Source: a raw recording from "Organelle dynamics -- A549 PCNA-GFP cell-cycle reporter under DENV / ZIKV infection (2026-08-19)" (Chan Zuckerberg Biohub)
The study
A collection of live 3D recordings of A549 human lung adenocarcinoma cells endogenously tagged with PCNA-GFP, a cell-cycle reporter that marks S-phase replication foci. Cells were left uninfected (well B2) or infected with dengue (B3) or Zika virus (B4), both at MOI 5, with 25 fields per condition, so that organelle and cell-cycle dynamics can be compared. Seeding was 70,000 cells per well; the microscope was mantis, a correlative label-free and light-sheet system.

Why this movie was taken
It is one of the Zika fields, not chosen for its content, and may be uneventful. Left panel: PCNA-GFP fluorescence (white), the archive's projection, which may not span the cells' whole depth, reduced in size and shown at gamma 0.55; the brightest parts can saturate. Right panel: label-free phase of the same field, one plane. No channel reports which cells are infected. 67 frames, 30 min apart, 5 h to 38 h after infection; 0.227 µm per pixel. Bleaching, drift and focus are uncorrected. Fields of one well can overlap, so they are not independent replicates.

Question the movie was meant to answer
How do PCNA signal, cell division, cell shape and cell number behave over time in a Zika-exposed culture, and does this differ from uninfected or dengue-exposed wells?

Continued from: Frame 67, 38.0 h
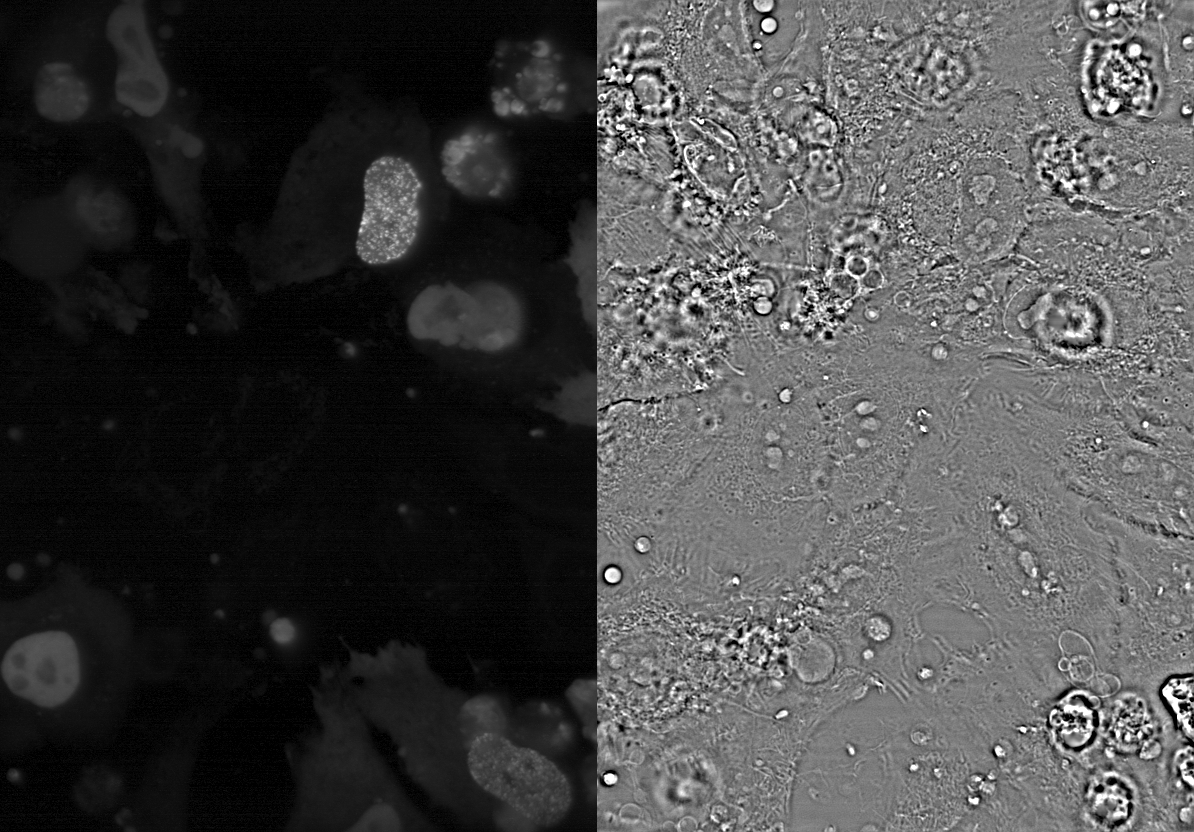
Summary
PCNA clamps polymerases to DNA, so the tagged protein forms foci in S phase, is smooth in G1 and G2, and spreads through the cell at mitosis. From 5 to 13.5 h these A549 cells cycled asynchronously. Replication foci coarsened and dispersed, and three traced cells entered mitosis about 2–2.5 h later, a fourth after about 3 h. Daughters re-imported PCNA within roughly an hour or two. Two upper nuclei entered S phase at 11.0–11.5 h but never divided: one faded slowly to near-smooth and died from 29.0 h, the other stayed punctate for about 21 h and fragmented by 33.0 h.

A cell with a lobed nucleus collapsed from 19.5 h. From 23.5 h, apoptosis-like fragmentation became frequent, taking PCNA-positive and PCNA-dim cells, often neighbours. Two cells turned granular about four hours before their nuclei broke up. Divisions nevertheless continued to 33.0–34.5 h, when one cell passed from a chromosome ring to two daughters; both appeared to bleb by 37.5 h. At 38.0 h, debris and rounded cells were widespread, yet two nuclei still held foci. The culture thus shifted from proliferation toward loss, without replication or mitosis shutting down first.

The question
This movie answers the question partly. It describes PCNA, division and shape well: foci and mitoses through 5–13.5 h, S-phase entry at 11.0–11.5, 22.0 and 31.0 h, rounding with rapid respreading as late as 34.5 h, and collapse without respreading from 19.5 h, especially 27.0–38.0 h. Cell number suffers from death late on, but I made no count; cells cross the edges, and PCNA-dim cells escape fluorescence counting. There is no synchronous cycle arrest.

Against other wells, strongly refractile area (rounded, blebbing or dead cells) rose here from about 3% to 18%. It ended at 1% and 5% in two uninfected fields, whose cells stayed flat and kept cycling, and rose from 5% to 31% in one denser dengue field. A second, denser Zika field rose from 12% to 32%, but dense packing raises this measure, and most of its layer stayed intact. Late death is therefore greater here than in those controls, and less easily blamed on light alone. With one well per condition and infection unmarked, it is compatible with Zika but unproven; reported A549 apoptosis is mostly around 48 h (PMC8835863).

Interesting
1. The upper-central nucleus held foci from 22.0 h, lost most of them between 34.0 and 34.5 h without coarse late-S clusters, and refilled by 35.5 h without mitosis. It is one continuously followed nucleus, and another nucleus kept sharp foci, so identity and focus errors are unlikely. A replication pause, re-replication or clamp loading at damage would each fit. I am confident of the event, unsure of the cause. Test with EdU pulses, DNA content and γH2AX.

2. Two daughters with abnormal nuclei died: the lobed one about six hours after mitosis, and the micronucleated one by 28.0 h. Faulty segregation may predispose cells to death, and cytosolic DNA sensing could contribute. Confidence is low, since cells with normal-looking nuclei also died. Test by tracking many lineages with a histone marker and cGAS reporter, with and without Zika.

3. Long S phases alone do not mark infection: in the uninfected fields several nuclei also held foci for about 13–18 h, one at least 20 h. What differs is the ending. Many uninfected nuclei passed through coarse clusters into smooth G2, whereas both long-S cells here died first. Confidence is low with so few cells. Test by scoring S-phase outcome across all wells, with viral-antigen staining.

